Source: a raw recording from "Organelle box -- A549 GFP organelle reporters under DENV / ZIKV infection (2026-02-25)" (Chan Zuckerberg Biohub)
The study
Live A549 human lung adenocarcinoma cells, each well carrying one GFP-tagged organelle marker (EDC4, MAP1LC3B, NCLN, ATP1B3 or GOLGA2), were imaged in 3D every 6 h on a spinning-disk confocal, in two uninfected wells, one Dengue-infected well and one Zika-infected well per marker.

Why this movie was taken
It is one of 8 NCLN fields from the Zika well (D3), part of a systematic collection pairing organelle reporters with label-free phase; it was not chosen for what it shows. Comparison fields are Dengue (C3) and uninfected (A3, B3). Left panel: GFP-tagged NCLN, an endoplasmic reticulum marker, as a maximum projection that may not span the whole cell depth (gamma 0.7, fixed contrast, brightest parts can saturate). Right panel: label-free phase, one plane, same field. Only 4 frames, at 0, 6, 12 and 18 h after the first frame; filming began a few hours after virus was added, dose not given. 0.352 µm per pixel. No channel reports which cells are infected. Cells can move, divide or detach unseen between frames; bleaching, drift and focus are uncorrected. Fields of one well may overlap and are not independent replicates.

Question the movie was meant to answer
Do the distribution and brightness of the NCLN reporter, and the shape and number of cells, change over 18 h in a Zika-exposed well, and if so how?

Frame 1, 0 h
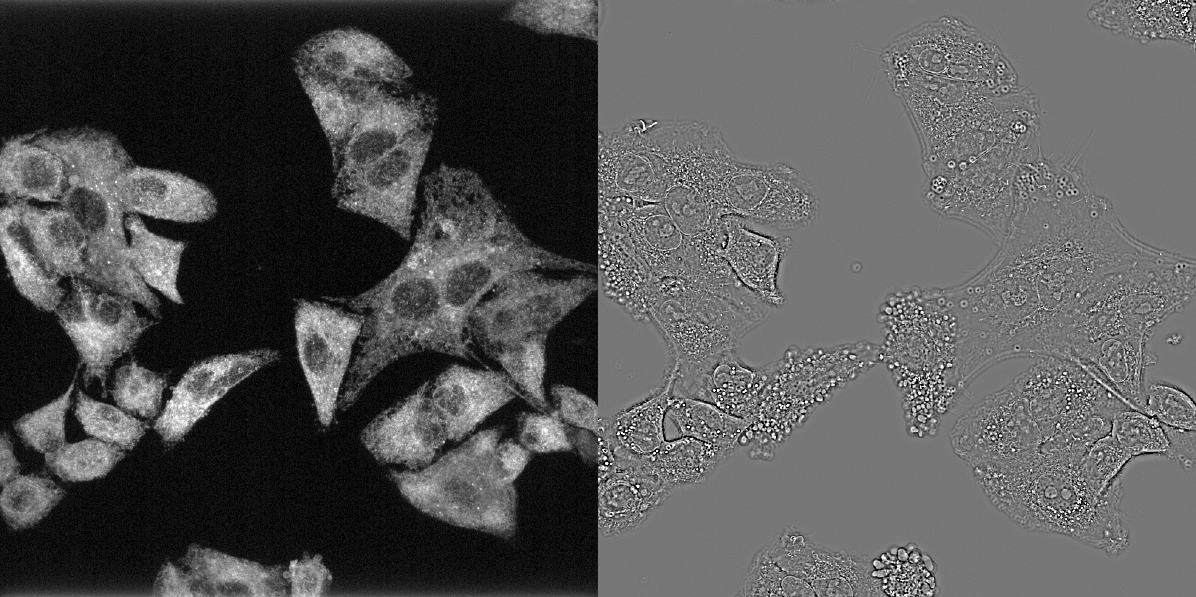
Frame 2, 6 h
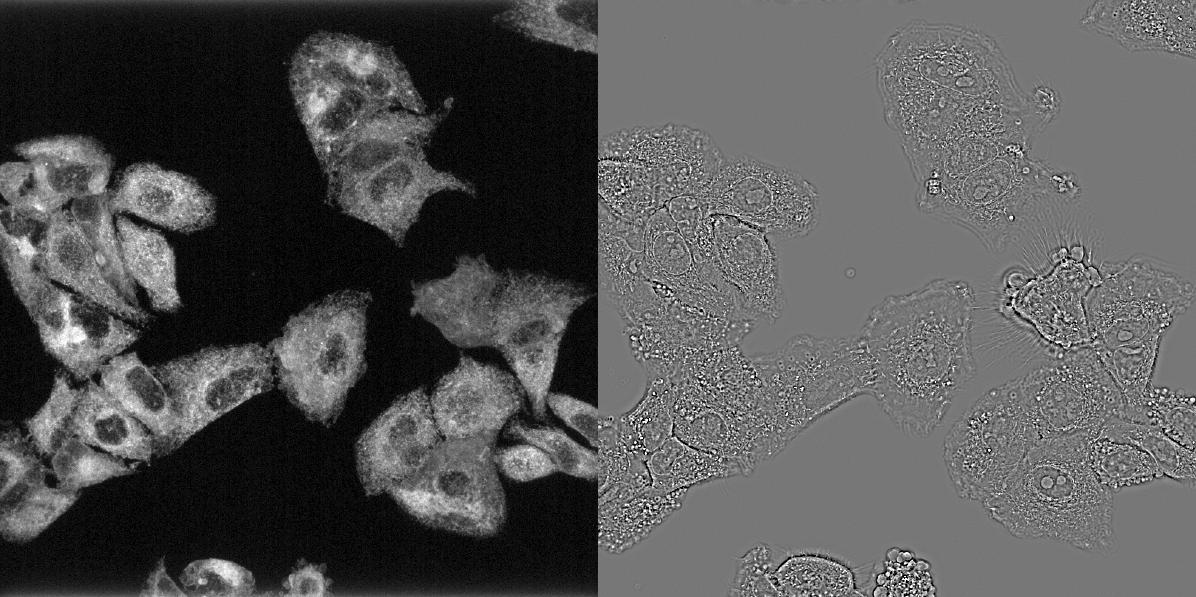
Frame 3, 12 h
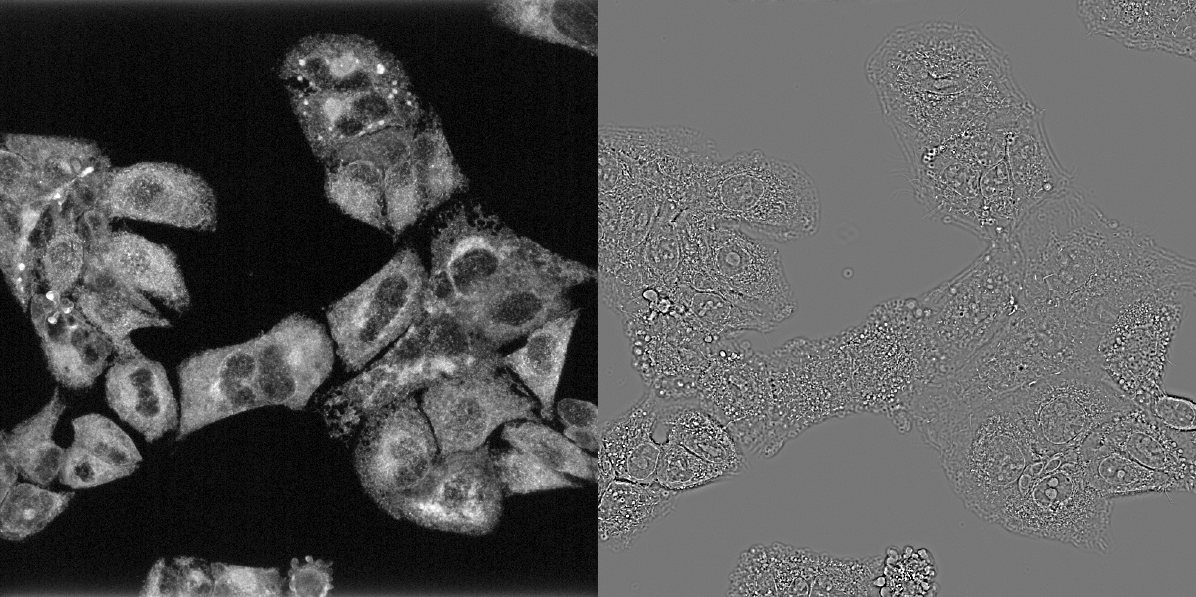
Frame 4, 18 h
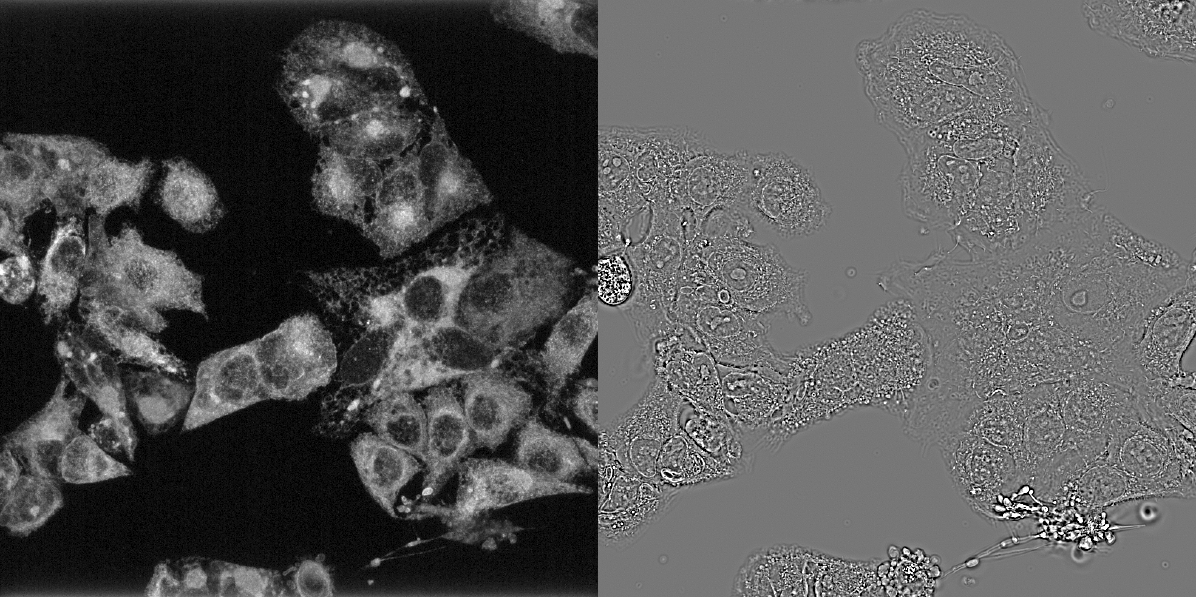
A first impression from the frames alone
ER bodies appear before the bright puncta, and later cells form bodies with no sampled puncta stage. Seen: two upper cells have juxtanuclear NCLN patches at 6 h, when bright puncta are few. Peripheral puncta become obvious at 12 h, after the patches exist, and are fewer at 18 h. The lower cells of the island have almost no bright puncta at 12 h, yet hold compact NCLN bodies at 18 h. Known from other work: Zika ER clusters can start in the periphery and merge inward. Inference: the order here does not simply support puncta founding the main body. Puncta could be late satellites, ER budding off a mature body for ER-phagy, or reporter aggregates. In the later cells a merging phase could still have fallen within the 6 h gap.

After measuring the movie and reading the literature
Zika cells' ER bodies precede most ER spots
In three cells followed in a Zika-exposed well, a compact clump of endoplasmic reticulum stood beside the nucleus at least one 6 h frame before most bright small spots appeared, but frames this far apart cannot show whether unseen spots built the clump or what the spots are.

Flaviviruses gather endoplasmic reticulum (ER) beside the nucleus, where they replicate. The reader reported that in two cells of a Zika-exposed well this mass appeared before bright peripheral puncta, and that the cells below formed masses with no puncta stage in the frames.

What cannot be settled comes first. Testing whether puncta found the body needs frames minutes apart plus LC3, LAMP1 and a viral RNA stain; none exist here. A test I could run, whether puncta later converge on the body, does not pass. My first version wrongly counted large puncta as bodies. Corrected and compared with random positions, median distance falls from 12 to 18 h (9.3 to 2.3 µm at an absolute cut; 8.5 to 5.7 µm at a relative cut), but the late puncta are closer than chance in only some settings.

The order itself is seen. In the upper pair, ER is diffuse at 0 h (1.8-1.9 times the group median), compact at 6 h (2.1-2.2) and denser at 18 h (2.3-2.6). Strong puncta number 0, 6, 16 and 14, so they are sparse, not absent, when the bodies exist. Their decline is clear in absolute brightness (14 to 5) and modest in relative terms (17 to 12). One ZIKV_8 cell repeats the order: 0, 0 and 5 puncta at 6, 12 and 18 h, with a sharp body at 12 h. That makes 3 of 3 cells that I followed and that gained clear puncta, chosen by eye. One ZIKV_3 cell and one ZIKV_8 group show both together in the first frame with either.

The lower cells have almost no puncta through 12 h and four bodies at 18 h; for one of the four, border puncta cannot be assigned. A ZIKV_8 pair formed two bodies with 0 strong puncta in four frames, and Dengue cells form bodies with few. These fit direct condensation, yet the published inward speed, 0.0413 µm/min (PMC10754076), covers about 15 µm in 6 h, so a whole merging phase could be missed.

By eye two uninfected fields lack such bodies, but my automatic body count did not separate conditions cleanly. Strong-spot density falls in both controls and ends higher in all four virus movies, against simple reporter aggregates, though some uninfected cells carry puncta. The projection could hide dim early puncta; it is unlikely to create the bodies.

PMC10754076 already describes large perinuclear with small peripheral clusters and later loss of the small ones. What remains is a modest timing detail in three A549 cells.

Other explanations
1) Unseen small clusters founded each body by merging within the 6 h gap. FOR: published inward speed covers nearly all distances in 6 h; 6-7 puncta at 6 h. AGAINST: at 6 h those puncta lie far out (median about 11 µm, beyond chance); ZIKV_8 pair shows 0 puncta in 4 of 4 frames. Cannot be tested at this sampling. About 50%.
2) Body condenses in place from perinuclear ER; puncta are a later, separate class. FOR: 3 of 3 counted cells; bodies without puncta in ZIKV_8 and Dengue. AGAINST: sampling gap. About 40%.
3) Puncta are ER-phagy or lysosomal ER: round, late, total signal falls; no LC3/LAMP1 marker, and GFP usually dims in acid lysosomes (established knowledge). About 20% for puncta.
4) Reporter aggregates: bright puncta also in a few uninfected cells. Against: density of >0.8 spots falls in 2 of 2 controls (12.0 to 4.6; 14.7 to 1.6 per 10,000 µm²) and is higher at 18 h than at 0 h in 4 of 4 virus movies (includes ER texture and debris). About 15% for puncta.
5) Projection, focus or saturation: a maximum projection can stack ER of a thicker cell into a patch and may miss planes holding early dim puncta. It cannot easily produce sharp bodies and round spots in spread cells beside unchanged neighbours. Under 5% for bodies; about 15% that it hides earlier puncta. (1 and 2 exclude each other; 3 and 4 concern puncta only.)

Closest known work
PMC10754076 (opened; text and captions, figures not seen) is nearest: live imaging of Zika-infected HeLa cells with an ER marker; a few large perinuclear and many small peripheral ER clusters by 20 hpi, growth, merging, inward motion, one main perinuclear compartment; Dengue similar. Same: central mass with small peripheral clusters and later loss of many. Differs: HeLa, another ER marker, 2 min and 2 h sampling. Left as new: only that in 3 A549 cells with NCLN the main body was visible one frame before most bright puncta; its Figure 2A caption (2 h series) may already show such cells.
PMC9640912 (opened): Dengue in U2OS, perinuclear ER signal rises over 20 h; passages read give no puncta order.
PMC13517270 (opened): Zika juxtanuclear ER compartment, NS3 makes a similar one; no order in passages read.
PMC7708840 (abstract only): dense central tubular ER matrices in Zika.
PMC5915449 (abstract only): progressive perinuclear Zika factory.

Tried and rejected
Convergence from a check withdrawn as evidence: peripheral puncta had been counted as bodies; the corrected test with a random-position null depends on threshold. The near balance of lost puncta signal and gained body signal is also dropped: it used the same body set; corrected values are puncta excess 59.4, 192.4, 106.7 (relative >0.8) and body excess 387.0, 347.5, 453.5.
Whole-field puncta counts with local normalisation did not separate conditions. Whole-field body counts did not cleanly separate them either (threshold 1.7, 18 h, per 10,000 µm²: Zika 14.8, 14.9, 9.4; Dengue 14.5; uninfected 9.9, 8.8), so the control contrast for bodies rests on unblinded eye inspection.
The bulk ratio used for the ZIKV_8 boxes (2.16, 2.21, 2.59) did not detect body onset between 6 and 12 h; that onset is by eye.
Phase showed nothing clearly matching bodies or puncta. Left island: small GFP spots at 0 h in one large cell could be a spots-first case but were weak (0 above 0.8) and not followed; overlap and debris prevent use. First script gave no output.

